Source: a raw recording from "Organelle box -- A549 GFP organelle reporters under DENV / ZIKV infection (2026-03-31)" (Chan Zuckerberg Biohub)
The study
Live A549 human lung adenocarcinoma cells, each well carrying one GFP-tagged organelle marker, were imaged in 3D every 6 h on a spinning-disk confocal, either uninfected (two replicate wells) or infected with Dengue or Zika virus. The collection allows organelles and cell shape to be compared across these conditions.

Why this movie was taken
It is one field of an uninfected control well (B3), one of 17 uninfected fields with this marker; fields of one well may overlap and are not independent replicates. Left panel: GFP-tagged EEA1, a marker for early endosomes, shown as a maximum projection that may not span the whole cell depth. Right panel: label-free phase of the same field, one plane. Scale 0.352 µm per pixel. Only 4 frames, at 0, 6, 12 and 18 h after the first frame, so cells may move, divide or detach unseen in between. Fluorescence has fixed contrast with gamma 0.7; the brightest parts can saturate. Bleaching, drift and focus are not corrected. There is no nuclear or membrane channel.

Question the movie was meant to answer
Without virus, how do the number, brightness and distribution of EEA1 signals, and the cells' shape, number and coverage, compare across 18 h?

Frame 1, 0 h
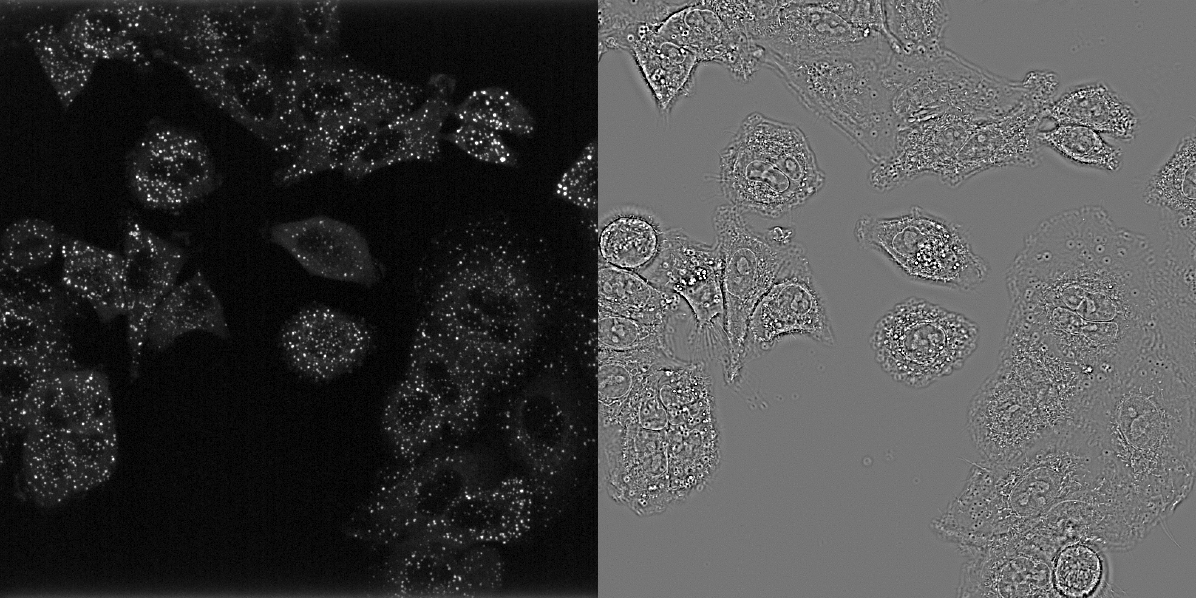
These A549 lung epithelial cells constantly take up membrane and cargo, and newly formed endocytic vesicles fuse into early endosomes, where cargo is sorted for recycling or degradation. From other work, EEA1 is a long coiled-coil tether recruited from the cytosol by active Rab5 and the lipid PI3P. It captures incoming vesicles and promotes endosome fusion. GFP-EEA1 puncta therefore report membrane-bound tether, and the diffuse haze is probably mostly the cytosolic pool. Without virus, the series tests how much this compartment and the cells change on their own, the baseline for judging Dengue or Zika effects.

At the start, the culture is subconfluent: flat cells form islands separated by bare substrate, with a few solitary cells. Most cells carry many separate endosomes scattered through the cytoplasm and sparse over the nuclei, with no single dominant perinuclear cluster. Cells differ strongly: a solitary spindle-shaped cell has mostly diffuse signal and few puncta, whereas a compact pair beside the upper island has large, bright ones. This may reflect expression level, Rab5/PI3P activity or cell thickness, since projection crowds endosomes in taller cells. Two strongly rounded cells in phase could be entering mitosis or weakly attached; without a chromatin marker, one frame cannot decide.

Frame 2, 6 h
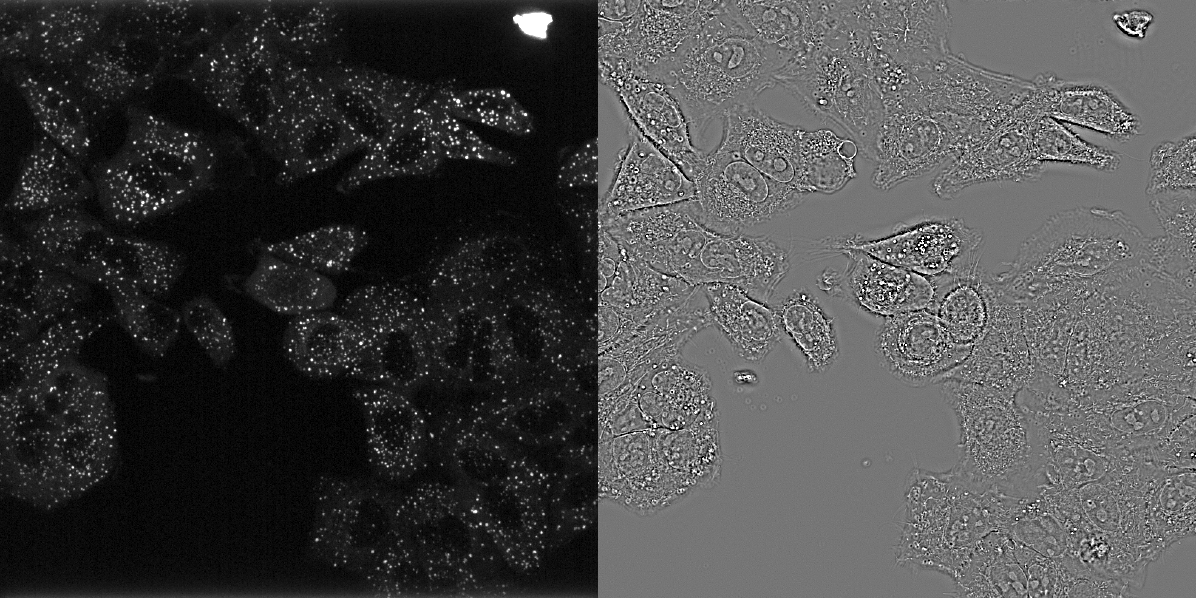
The uninfected cells spread, move and make new contacts while keeping a dispersed early-endosome network; covered area rises from about 59% to 70%. The upper-left islands now cover substrate that was bare, and the right-hand island has reached a small cluster where two solitary cells lay at 0 h. Growth may contribute, but migration into the field and unseen divisions cannot be separated at 6 h spacing. The compact, roundish cell at upper left has probably spread into the polygonal one now there; phase shows two outlined nuclei with no border between them, and bright EEA1 endosomes surround both, so it may be binucleate or a tight pair. The bright pair beside the upper island has elongated.

Most cells still carry separate EEA1 puncta throughout the cytoplasm, without general perinuclear collapse or loss; puncta per covered area stay near 64 per 1,000 µm². In the central cluster, a granule-rich cell with strong diffuse signal, probably the earlier spindle, still shows about 30 puncta. A few are brighter, but their number has not risen. Its new granule-rich neighbour has more bright puncta; it could be a sister or a migrant. The two rounded cells seen at 0 h are no longer evident, their fates unknown, but another strongly rounded cell, about 17 µm wide, now sits in the cluster and could be entering mitosis or weakly attached. The saturated, detached body at the upper edge is probably dead-cell material and should not count as endosomal signal.

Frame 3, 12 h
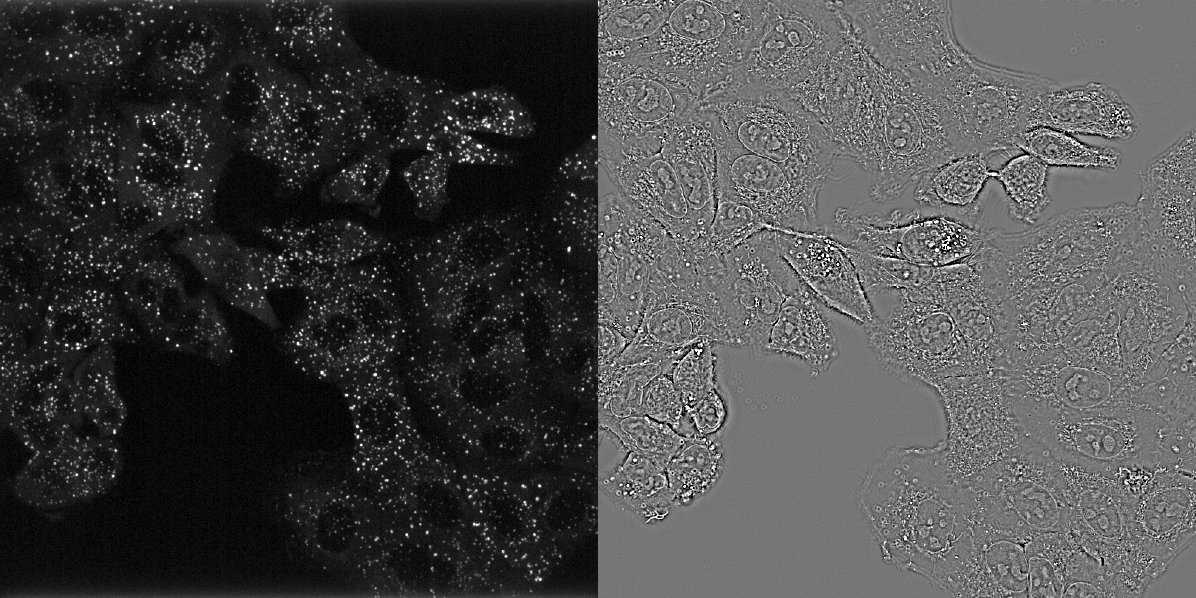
The uninfected cells keep closing gaps, now covering about 76% of the field, while their early endosomes stay dispersed. The left island and central cluster now touch through a spindle-shaped cell with strong diffuse EEA1 signal. This is probably the same granule-rich cell followed since 0 h; it again shows about 30 puncta, so low tether binding looks like a stable trait of this cell, whatever its shape.

Below the upper island, two compact cells are joined by a thin strand. They are probably recent daughters with an intercellular bridge, though division was not seen and a contact between neighbours could look similar. Both contain separate endosomes. The lower-left cells have become compact and thick-edged. Their group keeps nearly the same footprint but now shows about seven cell or nuclear outlines against about five at 6 h, so unseen divisions may have contributed.

The cell with two nuclei has spread, and no clear border separates them, favouring binucleate. Its puncta surround both nuclei, leaving a diffuse, puncta-poor margin. Puncta look brighter in several central and lower-right cells, but across the field their typical brightness is unchanged, while puncta per covered area rise slightly, to about 70 per 1,000 µm². No general perinuclear collapse appears.

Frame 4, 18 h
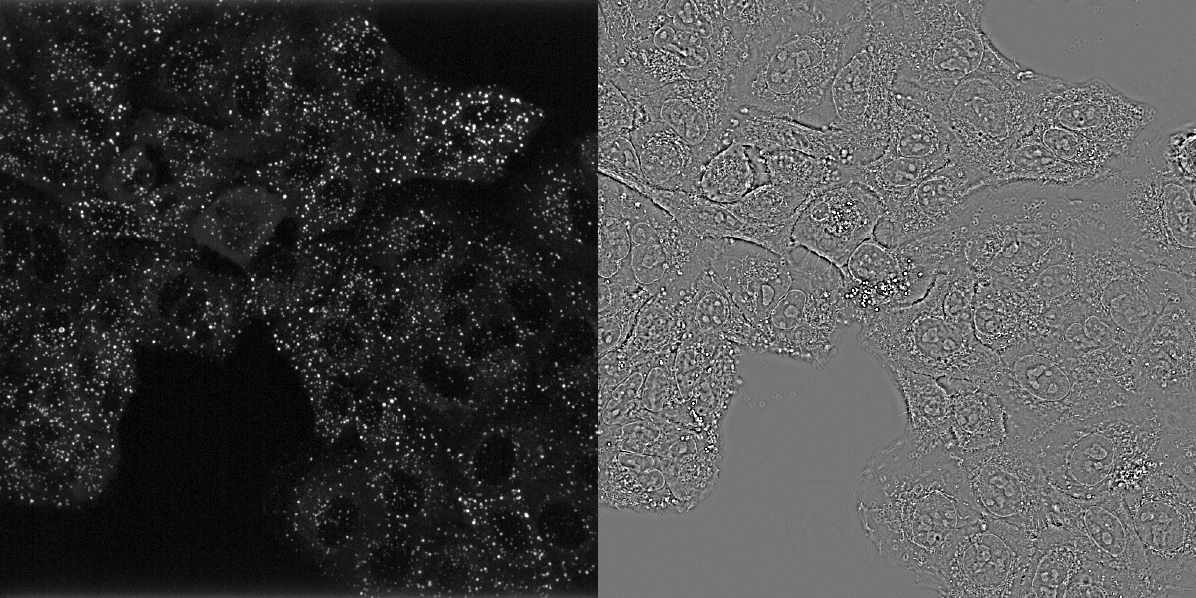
The uninfected cells have joined into a nearly continuous sheet, covering about 80% of the field, while their early endosomes stay dispersed. The gap between the upper island and central cluster has closed, leaving bare bays below and at upper right. The strand-linked pair has probably flattened into the sheet. The lower-left cells have flattened again too, with about eight nuclear outlines where about five lay at 0 h, in nearly the same footprint. Field-wide, phase shows roughly 60 nuclear outlines against about 35 at 0 h. That fits proliferation, since A549 cells divide about every 21 h (PMC4964947), but migration into the field could add to it.

The bright pair at the upper edge has flattened, yet its EEA1 puncta remain bright, so thickness alone is unlikely to explain the difference; expression or Rab5/PI3P activity may. The diffuse cell, probably the former spindle, is now polygonal and still has few bright puncta, though several dim ones have become detectable, so spreading has not raised its membrane-bound tether to its neighbours' level. The suspected binucleate cell can no longer be followed confidently; separate cells now lie near its position, leaving that reading unresolved.

Across 18 h, detected puncta rise from about 1,700 to 2,700, roughly in step with nuclei, while typical puncta brightness is steady. The cells therefore seem to maintain their early endosomes as they multiply and spread, without general loss or perinuclear collapse.

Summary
EEA1, held on early endosomes by active Rab5 and PI3P, is known from other work to tether incoming endocytic vesicles before fusion and sorting (PMC12162657). GFP-EEA1 puncta therefore report membrane-bound tether, while diffuse signal is probably mostly cytosolic. At 0 h, uninfected A549 cells formed separate islands with scattered endosomes. By 6 h, cells had covered bare substrate, the right-hand island had reached a small central cluster, and one cell there was strongly rounded. By 12 h, the left and central groups touched, the lower-left cells were compact and thick-edged within nearly the same footprint, and a strand-linked pair, possibly daughters, lay below the upper island. By 18 h, the upper gap had closed and the cells formed a nearly continuous sheet with two bare bays. Nuclear outlines rose from about 35 to about 60, so proliferation probably contributed alongside spreading and migration. Endosomes stayed dispersed and sparse over nuclei throughout, although cells differed strongly in puncta brightness and diffuse signal. Continued growth and remodelling of cell shape thus did not require general reorganization of this compartment.

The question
The movie answers it largely for one field. Distribution: all four frames show scattered EEA1 puncta, without general loss or perinuclear collapse. Coverage rises from about 59% at 0 h to 70, 76 and 80%. Nuclear outlines in phase, counted by eye at 0 and 18 h, rise about 1.7-fold; without a nuclear marker this is approximate. Many cells change from isolated or compact to polygonal. Detected puncta rise from about 1,700 to 2,700, roughly 45 per nucleus at both ends, and their density from about 64 to 76 per 1,000 µm² of cell. Typical puncta brightness changes by less than 10%, so no net bleaching or dimming is evident. Two other uninfected fields, one from the other well, show similar gains in coverage and puncta with little change in brightness. Projection depth, focus, saturation and puncta overlap still limit counts in single cells. Viral effects need matched infected wells.

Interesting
1. A probably continuous, granule-rich cell keeps strong diffuse EEA1, about twice the field median, and few bright puncta in all four frames. It shows about 30 puncta at 0, 6 and 12 h and about 43, mostly dim, at 18 h. Low Rab5/PI3P or excess tagged protein could explain this; the bright pair has a similar diffuse level at 0 h but many more bright puncta, which weakens excess alone. The pattern is clear, identity and cause less so. Tracking with Rab5 and PI3P probes, plus total EEA1 staining, would test it.

2. The upper-edge pair retains bright puncta while flattening by 18 h, with typical amplitude two to three times the field's in every frame. Higher expression or larger endosomes are possible. Persistence is fairly sure, the cause uncertain. Compare full 3D endosome volumes and dextran uptake with endogenous EEA1 staining.

3. Phase-visible granules are abundant in the diffuse cell in all four frames, without matching bright EEA1 puncta. A neighbouring cell at 6 and 12 h is equally granule-rich but has many bright puncta, so granules do not go with low tether binding. They may be lipid droplets, lysosomes or lamellar bodies; lipid droplets and lamellar bodies have been imaged in A549 cells (PMC7846596). Lack of correspondence is moderately sure because phase shows one plane. LipidTOX, LAMP1 and ABCA3 labelling would distinguish them.

